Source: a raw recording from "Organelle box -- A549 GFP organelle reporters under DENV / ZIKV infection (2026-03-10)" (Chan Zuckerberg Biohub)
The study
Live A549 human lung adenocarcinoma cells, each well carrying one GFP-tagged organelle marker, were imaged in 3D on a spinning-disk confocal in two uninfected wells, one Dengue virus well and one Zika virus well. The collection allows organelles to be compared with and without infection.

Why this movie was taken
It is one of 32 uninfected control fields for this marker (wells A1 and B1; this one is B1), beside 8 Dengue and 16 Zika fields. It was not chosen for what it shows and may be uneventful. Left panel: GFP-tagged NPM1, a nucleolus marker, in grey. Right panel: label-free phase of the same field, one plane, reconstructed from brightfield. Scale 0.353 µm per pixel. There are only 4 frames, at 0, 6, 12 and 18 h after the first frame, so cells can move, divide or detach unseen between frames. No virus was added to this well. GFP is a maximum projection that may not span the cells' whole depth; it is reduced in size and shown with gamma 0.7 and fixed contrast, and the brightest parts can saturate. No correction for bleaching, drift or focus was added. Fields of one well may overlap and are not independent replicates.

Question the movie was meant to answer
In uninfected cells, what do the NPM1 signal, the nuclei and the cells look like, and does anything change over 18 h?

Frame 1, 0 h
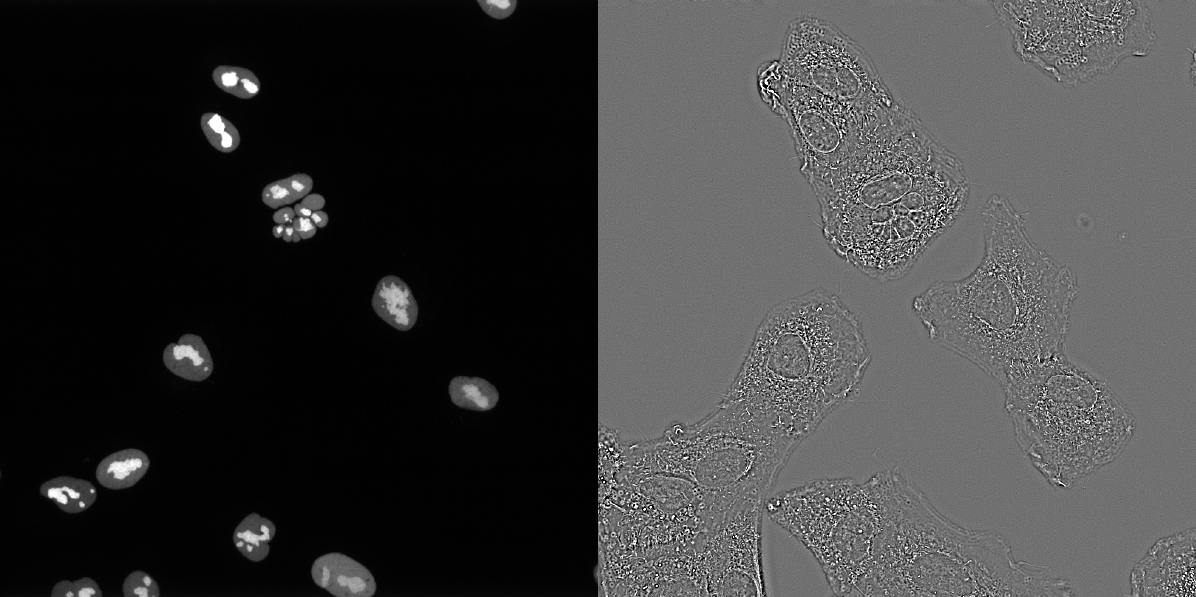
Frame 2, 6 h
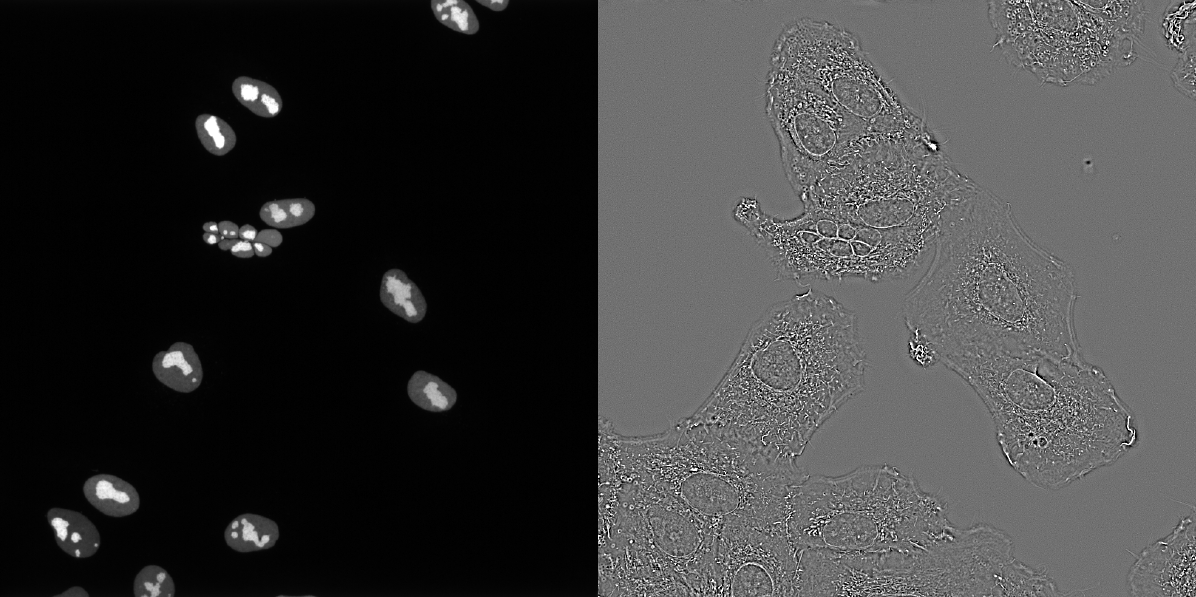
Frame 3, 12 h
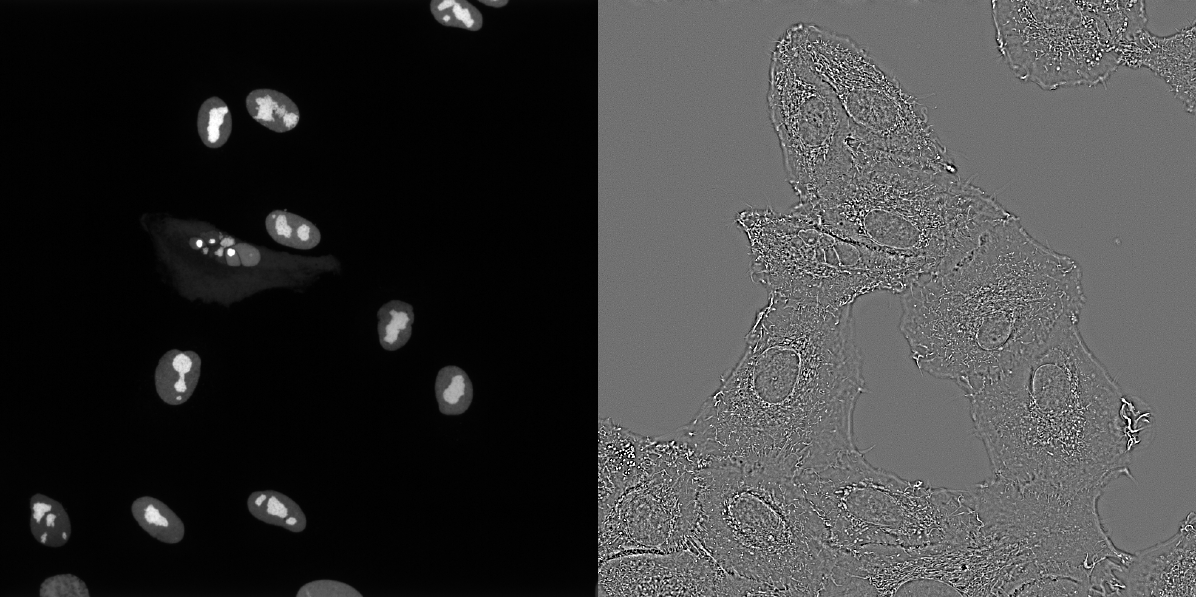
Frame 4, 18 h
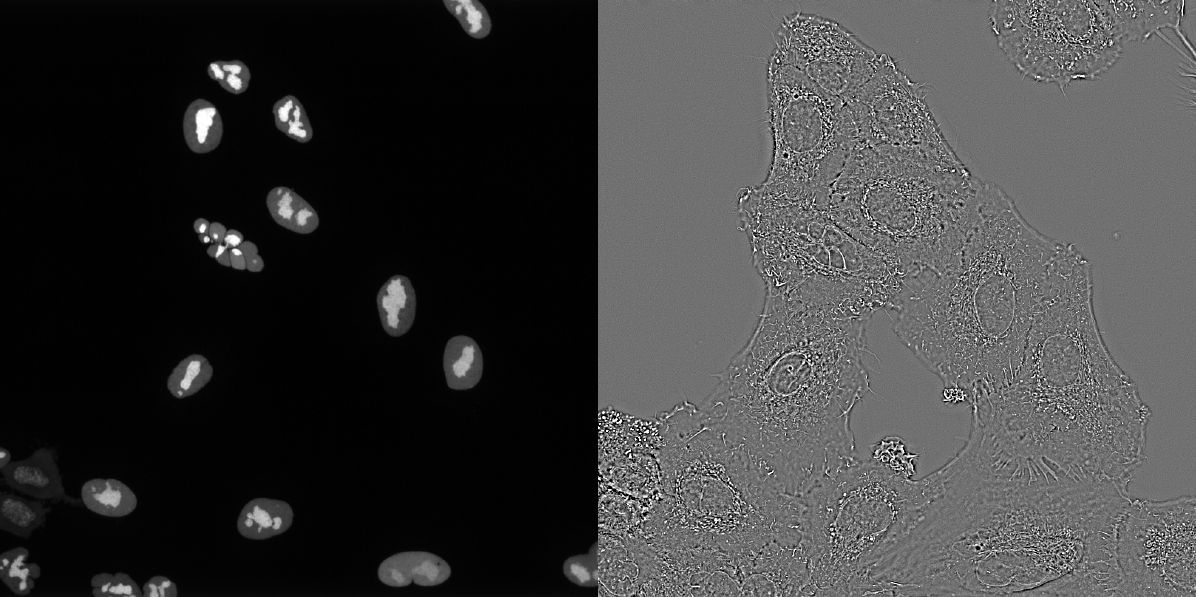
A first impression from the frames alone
Whole-cell NPM1 leak from a fragmented nucleus fully reverses within 6 h. Seen: NPM1 is confined to the lobes at 6 h, fills the cytoplasm out to the cell tips at 12 h with several lobes depleted, and at 18 h the cytoplasm is dark again and most lobes are refilled. The same double-row cluster persists, so the cell survived without an evident division. Known: envelope ruptures can be repaired, but micronuclei often stay ruptured. Inference: one or more lobes ruptured and resealed, or import and retention failed briefly across lobes. A transient export or import defect would look the same. The recovery of several lobes is the unexpected part.

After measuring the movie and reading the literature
Fragmented nucleus leaks protein, then recovers it
In one uninfected lung cancer cell with a nucleus split into about ten lobes, some lobes spilled a nuclear protein through the whole cell while at least two others kept theirs, and six hours later the protein was back inside; a torn and resealed nuclear membrane is the likely but untested cause.

Rupture and repair could not be tested here: no envelope, DNA or rupture marker was filmed and frames are 6 h apart. What follows is one cell and one event.

NPM1 normally sits in the nucleolus and more thinly in the nucleoplasm. One uninfected A549 cell has a nucleus in about ten packed lobes. At 0 and 6 h NPM1-GFP is confined to them; at 12 h it fills the cytoplasm to the cell tips; at 18 h it is back inside.

That much is solid. Cytoplasmic signal beside the cluster is 0.79, 0.85, 35.1 and 0.71 linearised units. Whole-cell GFP is about 590-672k at all four times, with 37% in the cytoplasm at 12 h. The balance is approximate: an intact neighbour varies 408-489k. A maximum projection could shift totals and lobe levels, but not produce a cell-shaped cytoplasmic signal in one frame of one cell.

The informative detail is that lobes disagree. At 12 h two upper-left lobes read 91 and 96, and dim areas beside them about 60, while two right-hand lobes in the same cytoplasm kept 206-244; one is intermediate. A cell-wide transport failure should not spare individual lobes. A local breach is the better account, about 0.8.

Mitosis or slippage is the main rival, about 0.12. Post-mitotic cells here have equally bright cytoplasm, and a speckle count failed to separate them from interphase nuclei. Against it, GFP was not halved, the cell stayed single and spread, and a large end lobe with one central dot is recognisable at all four times.

One measurement complicates a simple leak. Nucleolar-level signal also fell by about half at 12 h and largely returned (342k, 163k, 285k). Exchange out of nucleoli during a long leak would do this; so might partial nucleolar disassembly.

The idea that recovery of several lobes is unexpected needs tempering. Nucleolar material seems to bridge two lobes at 18 h, so one hole and one repair may suffice. Micronuclear rupture is called generally irreversible, but main nuclei are typically repaired within minutes, with half-times near an hour in lamin-deficient cells. The nearest paper, PMC5527285, reports leaks averaging 15 min in artificially fragmented HeLa nuclei. What is left is lobe-selective loss and refilling in one unperturbed cell.

It was seen in 0 of 5 other movies. A ZIKV_4 binucleate cell leaked weakly at 6 h and cleared by 12 h, but its nuclear total was not conserved and it later rounded up. The record reports nothing of this. Within this field at least, cytoplasmic NPM1 appeared without virus.

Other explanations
1. Mitosis or slippage between frames, about 0.12. For: post-mitotic cells here have cytoplasmic rings of 22-34, like this cell's 24-35, and nucleolar signal fell by half. My speckle count to separate the two did not discriminate (20 peaks in the cluster; 9, 10, 22 and 43 in daughters, one with a poor mask; 12 and 30 in interphase nuclei), so the 'finely speckled' difference is by eye only. Against: GFP total not halved, one spread cell, two lobes at full level beside empty ones, and the same landmark lobe before, during and after.
2. Cell-wide export or import fault, about 0.04. Against: 2 lobes at 206-244 against 60-96 in the same cytoplasm. Lobe-specific pore deficiency remains possible.
3. Dying cell, about 0.01: spread and refilled at 18 h.
4. Artefact, about 0.03. A maximum projection can move apparent totals and add overlying cytoplasm to lobes, but cannot make a cell-shaped cytoplasmic signal appear for one frame in one cell. A change of lobe height or focus could alter lobe levels somewhat, not the 40-fold ring change; the neighbour stays nuclear.

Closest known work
PMC5527285 (passages opened), nearest: PPP1R12A-depleted HeLa cells with fragmented nuclei show NLS efflux to near-equal levels, average 15 min, 56 events in 292 cells over 4 h; 0 in 83 controls. Same: transient compartment loss with fragmented nuclei. Differs: induced, NLS reporter, HeLa; no lobe-selective loss in the passages read. Left as possibly new: some lobes lose and regain NPM1 while sister lobes retain it, in 1 unperturbed A549 cell.
PMC4962089 (passages opened): spontaneous ruptures in lamin A/C-deficient cells, recovery half-time 54 ± 44 min.
PMC10933478 (passages opened): nuclear ruptures typically repaired within minutes; persistent micronuclear rupture.
PMC11445188, PMC8080619, PMC8605325, passages opened: micronuclear rupture generally irreversible or persistent; larger or gene-dense micronuclei more stable (PMC8605325).
PMC6465242 (passages opened): ESCRT-III acts on micronuclei.
PMC8035210 (passages opened): heterogeneous protein accumulation across compartments of multinucleated cells.
PMC8657813, PMC8750110 (abstracts only): transient interphase ruptures.

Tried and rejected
Watershed lobe splitting merged neighbours; hand-placed patches with ±1 px shifts were used. The a check mask at 6 h merged the oval nucleus; the 6 h total comes from checks. Cytoplasm boxes in a check at 0 and 6 h (7.4, 2.7) exceed background (about 0.6); they probably include cluster halo, so the rings of a check are preferred. Speckle counting failed to separate daughters from interphase nuclei. The nucleolar drop uses an eroded mask at 6 and 18 h but the full window at 12 h, so it is if anything understated; saturation also clips it. The ring screen finds the known event (23.9) and post-mitotic cells but skips edge and crowded nuclei. Weak cytoplasm in unB_4 at 0 h (ring 4-8, two adjacent cells) and some DENV_7 cells (ring 4-9) were not resolved as leak or late post-mitosis. Solidity count mixes touching nuclei. Searches 19, 24, 35 returned nothing relevant.

